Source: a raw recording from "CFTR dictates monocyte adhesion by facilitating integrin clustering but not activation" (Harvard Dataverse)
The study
The authors ask how the chloride channel CFTR, mutated in cystic fibrosis, affects monocyte adhesion and the integrins involved. In this assay, monocytes are filmed in a flow chamber on three experiment days, with or without the chemokine CCL2 and with 0, 10 or 50 µM CFTR inhibitor.

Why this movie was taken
It is one of many fields recorded so that cell behaviour under flow could be compared between conditions. This field is CCL2 without inhibitor, 14 September 2022. The authors' sheets label the run '5P10I10CCL2'; the paper describes a P-selectin and ICAM-1 coating. 'Adherence' names the assay, not what each cell does. Monocyte source, shear stress and time since flow began are not known; no addition during the movie is recorded. Single-panel transmitted light with DIC-like relief; no fluorescence, so integrins cannot be seen. Dark bands at top or bottom appear to be channel walls. Flow is right to left (inferred from motion). 512 × 512 px, about 0.97 µm per pixel (inferred); 30 raw frames, 0.1 s apart (inferred), 0 to 2.9 s, no printed clock, fixed contrast, no registration. Such a short clip cannot show slow changes, and cell density differs between fields.

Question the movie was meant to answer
Over about 3 s, which cells move and which keep their position under flow, and how does each moving cell travel?

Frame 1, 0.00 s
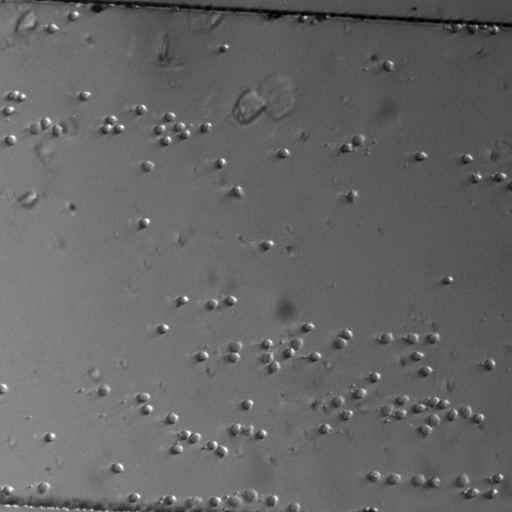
Monocytes are being held against, or carried over, a coating that stands in for inflamed vessel wall. From other work, P-selectin catches PSGL-1 on the cell through bonds that form and break quickly, so a cell in flow slows and rolls. CCL2 acting through its receptor CCR2 then drives β2 and α4β1 integrins toward high affinity, and the β2 integrins LFA-1 and Mac-1 can bind ICAM-1 firmly enough to stop the cell. The study asks whether CFTR influences this integrin step; here the channel is uninhibited and CCL2 is present, so this field is a reference for the inhibitor conditions.

At this moment, many monocytes lie at or near the coated surface, mostly in sharp focus, compact and round at roughly 10 µm across. About two dozen, mainly in the lower groups and along the lower wall, are paler and up to about 13 µm across, as cells beginning to flatten might be, although a different subset would look similar. None is clearly polarised, so crawling is not evident. The cells are unevenly distributed, with loose groups and a few touching neighbours, densest in the lower half of the channel. Grouping could reflect uneven coating, uneven delivery, or bound cells capturing passing ones; a single frame cannot separate these. Nor can roundness distinguish arrested cells from rolling ones. Displacement along the flow over the next 3 s is the real test, although a stationary cell would not reveal which bond holds it.

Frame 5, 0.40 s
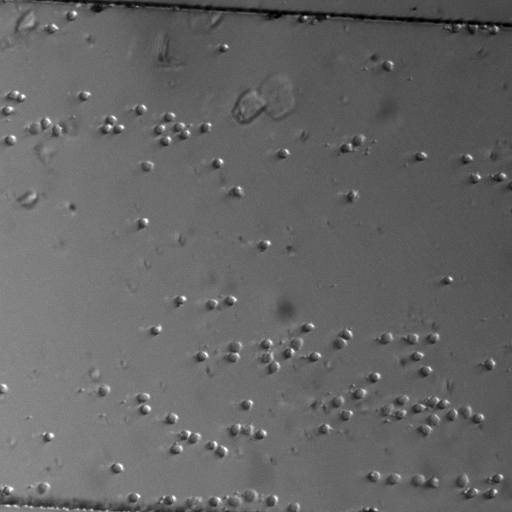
Most monocytes resist the flow, while a minority slip downstream through what is probably selectin-supported rolling. Nearly all cells in the dense lower groups hold position, including touching neighbours, but several mostly isolated cells shift about 1.5 to 3 µm downstream in 0.4 s, roughly 3 to 7 µm/s. Such displacements are far too fast for active migration, so the flow is driving them; yet they are hundreds of times slower than free transport, because at 0.20–0.30 s an unattached object, probably a monocyte, crosses the field as a faint streak over 200 µm long in 0.1 s. The slow cells must therefore be braked at the surface.

The fastest obvious mover, with no close neighbour in the lower half, travels almost 7 µm, less than one diameter. About 5 µm of that comes in the first 0.2 s, when the cell briefly smears along the flow; it then slows sharply without clearly stopping. One explanation is that rear PSGL-1–P-selectin bonds broke and new bonds formed ahead, braking it. Cell rotation is not resolved, so sliding remains possible. The stationary cells fit integrin arrest on ICAM-1, but 0.4 s cannot exclude a pause between rolling steps.

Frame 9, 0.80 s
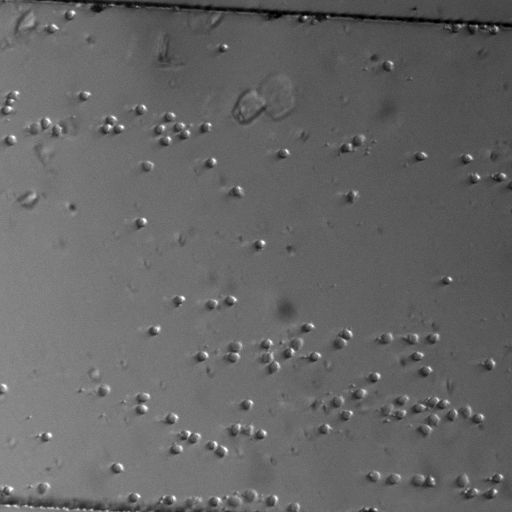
Two travel modes now stand out: slow slip and abrupt release followed by braking. An isolated monocyte in the upper part of the channel advances about 6.5 µm. More than half of that comes in the first 0.1 s, and it then continues at about 9 µm/s. A second solitary cell in mid-channel creeps until 0.70 s, then jumps about 2.5 µm in the last 0.1 s. Such jumps fit the loss of a load-bearing P-selectin–PSGL-1 attachment; in neutrophils rolling on P-selectin, the break of a single membrane tether causes a forward microjump (PMC4928115). Several other isolated cells drift only 1.5 to 4 µm downstream.

The sharpest event is at the downstream end of the upper group. A small monocyte sits against the upstream side of its neighbour until 0.60 s. By 0.70 s it has swung around it, moving about 10 µm and lodging between that cell and another. This implies roughly 100 µm/s. The neighbour's own position does not change, so the two did not simply exchange places. By 0.80 s the small cell has crept only about 1 µm farther, so neighbours probably obstruct or shelter it, or offer cell–cell selectin tethers; contact alone cannot distinguish these.

Most other grouped cells still hold position, strengthening the case for firm adhesion without identifying the integrin.

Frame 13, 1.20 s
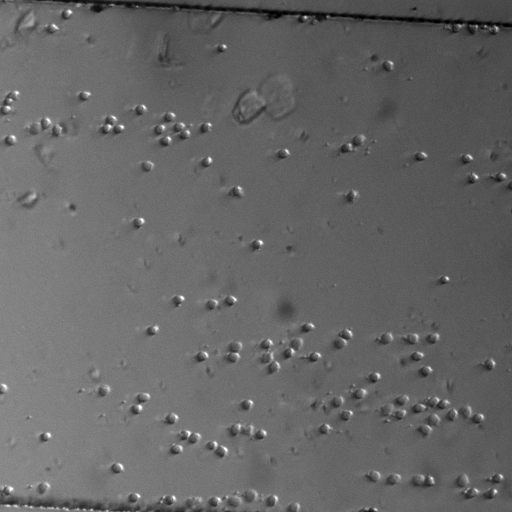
Neighbouring monocytes in nearly the same flow are held very differently, so surface attachment, rather than shear alone, probably decides who moves. In a touching pair in the lower half of the channel, one cell holds position while its partner, beside it across the flow, slips about 4 to 5 µm downstream. The moving cell covers about 2 µm in the first 0.1 s and then slows to a near stop. That decay fits selectin bonds breaking and the load passing to new or stretching membrane tethers, although tethers are not visible. It also shows that touching a stationary cell does not by itself prevent slipping.

By contrast, an isolated monocyte in the upper half creeps about 4 to 5 µm fairly evenly, and several other solitary cells drift 1 to 3 µm. The dense lower groups stay fixed. With CCL2 available to all, uneven integrin activation or patchy P-selectin and ICAM-1 could explain the split; this view cannot separate them.

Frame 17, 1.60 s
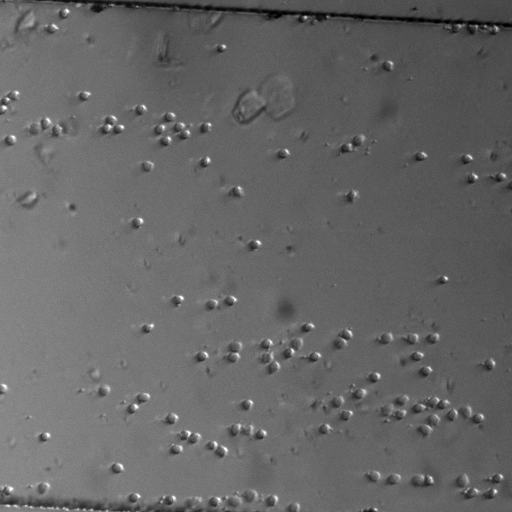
Several monocytes that had paused slip again, so a brief stop here is not proof of integrin arrest. In the touching pair of the last note, the partner that had nearly halted creeps another 4 µm downstream, until it trails diagonally off its stationary neighbour. Its braking was therefore temporary, and any cell–cell attachment was too weak to hold it.

An isolated monocyte upstream of this pair's row, nearer mid-channel, barely moves for 0.1 s, advances about 4.5 µm mostly over the next 0.2 s, then slows again. This pause–slip–brake cycle fits P-selectin–PSGL-1 bonds that load, fail and are replaced. Another solitary mid-channel cell instead creeps about 2 µm more evenly, perhaps because more bonds share its load.

At the downstream end of the upper group, two touching cells shift together by about 3 µm while a third, just upstream, stays. They may be linked, or simply released together.

Nearly all densely grouped cells still hold position, now for 1.6 s, which makes firm adhesion more likely for them than for the solitary cells.

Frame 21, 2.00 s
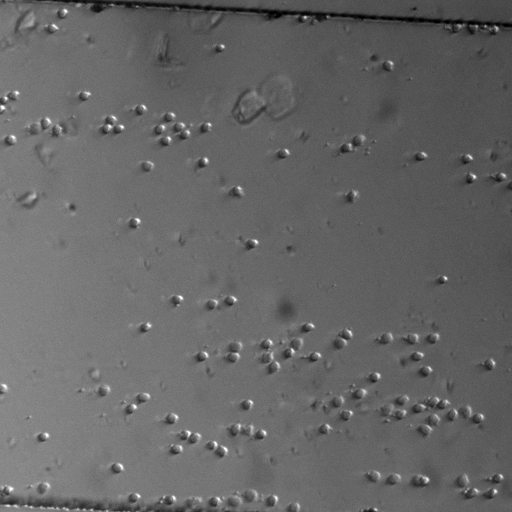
The moving monocytes have settled into slow creep, with none of the sudden releases of earlier intervals. The solitary cells that do move advance only about 1 to 3 µm. The clearest, in mid-channel, covers about 3 µm in small steps that shorten slightly toward the end, with no full stop. This fits several P-selectin–PSGL-1 bonds sharing the load, so each failure lets the cell slip only slightly. Pure rolling over 3 µm would turn a 10 µm cell by only about 35°, so sliding remains possible.

Near the lower wall, a small monocyte that had been nearly stalled against its downstream neighbour since about 0.8 s advances another 4 µm and now overlaps it. The neighbour barely shifts, so its attachment probably withstands the contact.

Many solitary monocytes among the creeping ones stay fixed, roughly twice as many as move. This qualifies my earlier contrast: isolation does not by itself predict slipping, and grouping is not needed to hold. Differences in integrin activation or local coating remain more plausible, though unresolved.

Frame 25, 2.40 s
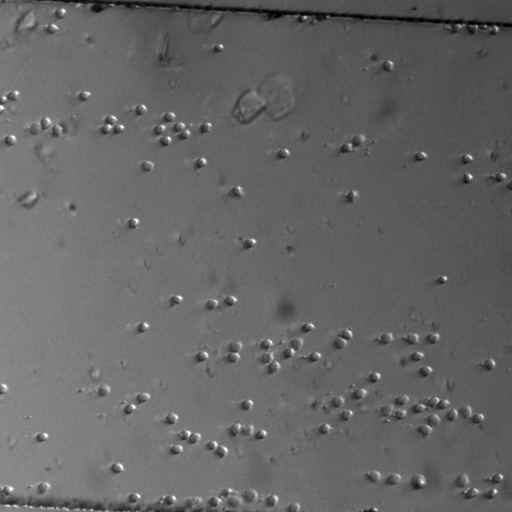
The flow delivers a new monocyte, which goes from free transport to capture within about 0.1 s. At 2.20–2.30 s a cell sweeps downstream along the lower wall as a streak, covering more than 100 µm in 0.1 s (above 1 mm/s), and the streak passes over cells already attached there. At 2.40 s a small monocyte lies just beyond the streak's end, beside those cells. It is very probably the same cell, slowed abruptly. Its stay is still untested. New P-selectin bonds could have caught it, and so could collision with the attached cells or L-selectin–PSGL-1 bonds to them; leukocytes can bind one another this way (PMC5437312).

Farther upstream along that wall, the small monocyte that ran into its neighbour advances roughly another 5 µm and now lies largely over the neighbour's outline. The neighbour still barely shifts, so its attachment probably resists the added load. The small cell is probably riding over it, driven by drag with or without such cell–cell bonds.

Three solitary mid-channel monocytes each creep about 2 µm, fairly evenly, consistent with shared selectin load. One near the upstream edge slips about 4 µm. Most grouped cells and several solitary ones remain fixed, consistent with firm adhesion over 2.4 s.

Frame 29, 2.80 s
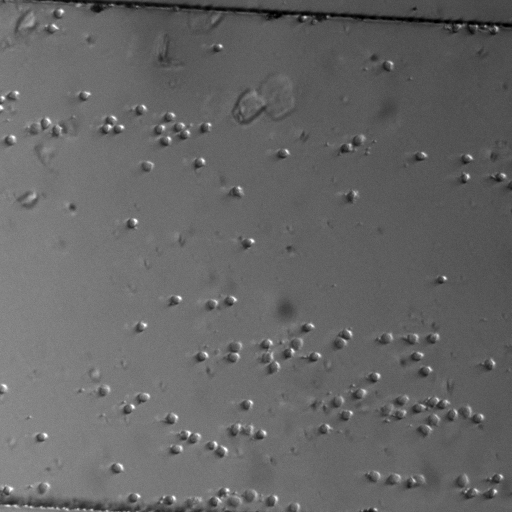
The small monocyte near the lower wall comes round to the far side of its neighbour, showing that cell contact delayed it but did not hold it. It lay over the neighbour at 2.40 s and emerges on the downstream side by 2.80 s, still touching, after advancing about 8 µm. The larger, paler neighbour stays within about 1 µm of its place, so its surface attachment survived the encounter, as firm integrin adhesion would allow. The passing cell may have rolled on short-lived L-selectin–PSGL-1 bonds, but unbonded sliding over or around the neighbour would look the same.

The newcomer farther along that wall remains, shifting only about 3 µm in 0.4 s, more than a hundred times slower than it arrived. Its capture has therefore lasted, through surface selectin tethers, bonds to the attached cells it touches, or their obstruction.

Several solitary monocytes still creep about 1 to 2 µm, while others and nearly all grouped cells remain fixed. Holding for 2.8 s supports arrest, but cannot identify the integrin or rule out a long pause.

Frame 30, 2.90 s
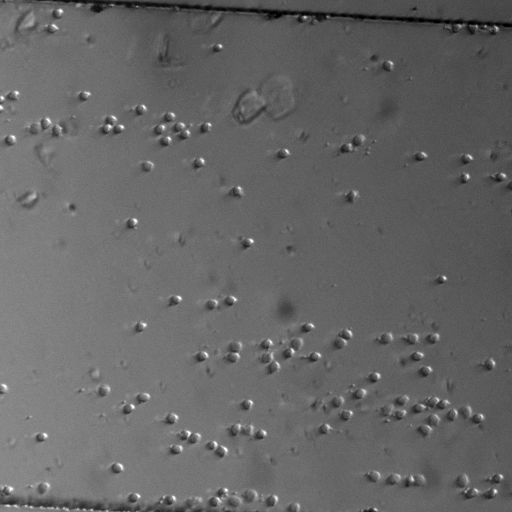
Little changes in this last 0.1 s: the flow pulls a few monocytes up to about 1 µm farther while nearly all others hold. The small monocyte that rounded its paler neighbour shifts another 1 to 1.5 µm downstream but still appears to touch it. The newcomer along the lower wall also advances about 1 µm, so it is slowed but not arrested.

Across the clip the two populations barely overlap. About 90 monocytes, grouped and solitary, stay within about 0.3 µm of where they began, as integrin arrest on ICAM-1 would predict, whereas the 14 movers present from the start each travel about 6 µm or more. The movers go by uneven slow slip, with occasional abrupt releases and braking, probably as P-selectin–PSGL-1 bonds fail and re-form. The movie cannot tell rolling from sliding, identify the integrin, or show whether held cells would stay beyond 2.9 s. Any effect of CFTR requires comparison with the inhibitor fields.

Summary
Monocytes under flow are pulled downstream by drag and held by bonds to the coating. From other work, fast P-selectin–PSGL-1 bonds slow a cell, and CCL2-activated β2 integrins can then arrest it on ICAM-1. Here most monocytes keep their position to within about 0.3 µm from 0.00 to 2.90 s. A minority creep unevenly, the fastest solitary ones covering about 20 µm (7 µm/s on average) and most others about 6 to 17 µm. Their pauses, slips and braking fit bonds that fail and are replaced. Unattached objects, probably free cells, cross as faint streaks at more than 1–2 mm/s, so even the movers are strongly braked.

Contact has mixed outcomes. At 0.60–0.70 s a small monocyte at the downstream end of the upper group swings round its neighbour, about 10 µm in 0.1 s, then drifts on beside the cell it reached. Near the lower wall, another small monocyte stalls against a paler neighbour from about 0.80 s, overlaps it by 2.40 s and lies on its downstream side, still touching, by 2.90 s, while the neighbour holds. At 2.30 s a cell streaks along that wall over attached cells, and at 2.40 s a newcomer is held just beyond them, creeping at under 10 µm/s.

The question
The movie answers most of it. Comparing 0.00 with 2.90 s clearly separates two populations: of about 107 tracked monocytes, 14 move 6 µm or more and the rest stay within about 0.3 µm; the late newcomer makes 15 movers. Most movers are solitary or at group edges, but about two-thirds of solitary cells also hold, as do nearly all in the dense lower groups. All clear movers go downstream, mostly by slow, uneven slip (0.80, 1.60 and 2.40 s), with occasional abrupt release (0.60–0.70 s) or passage past a neighbour (2.00–2.90 s). Rolling cannot be told from sliding, because rotation is unresolved. Holding for 2.9 s supports arrest but proves neither its duration nor its integrin. Companion fields from the same day link holding to the chemokine: in two fields without CCL2, over 80% of tracked cells creep 3 µm or more and under 6% hold, against roughly 10–30% moving in this and two other CCL2 fields. This fits CCL2-driven integrin arrest, though few fields were compared and cell density differs.

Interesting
1. Larger, paler monocytes hold: of about 25, only the cell that passes its neighbour moves, against 13 of 45 cells high in relief. Paler cells may have begun to flatten, enlarging their contact; they could also be a different subset. The association is moderately sure, the cause unsure. Interference reflection imaging of contact area, with CD14/CD16 staining, would test it.

2. Three fast solitary movers slow from about 9–12 µm/s in the first second to about 5 µm/s in the last. Progressive integrin engagement is possible, but so is chance, since cells chosen for early jumps will tend to slow. A monocyte near the upstream edge speeds up from about 2 to 7 µm/s, and another near the upper wall keeps about 5 µm/s, arguing against a simple fall in flow. Confidence is low; longer tracks with tracer beads, with and without integrin-blocking antibodies, would help.

3. A struck neighbour may hold or drift: the paler cell holds, whereas the upper group's downstream cell leaves with its new partner. Collisions might test attachment strength, but that cell was already creeping before the contact at 0.70 s. The newcomer's capture beside attached cells suggests that bound monocytes may also help recruit passing ones. Confidence is low; many scored collisions and captures, with L-selectin or PSGL-1 blocked, would test it.

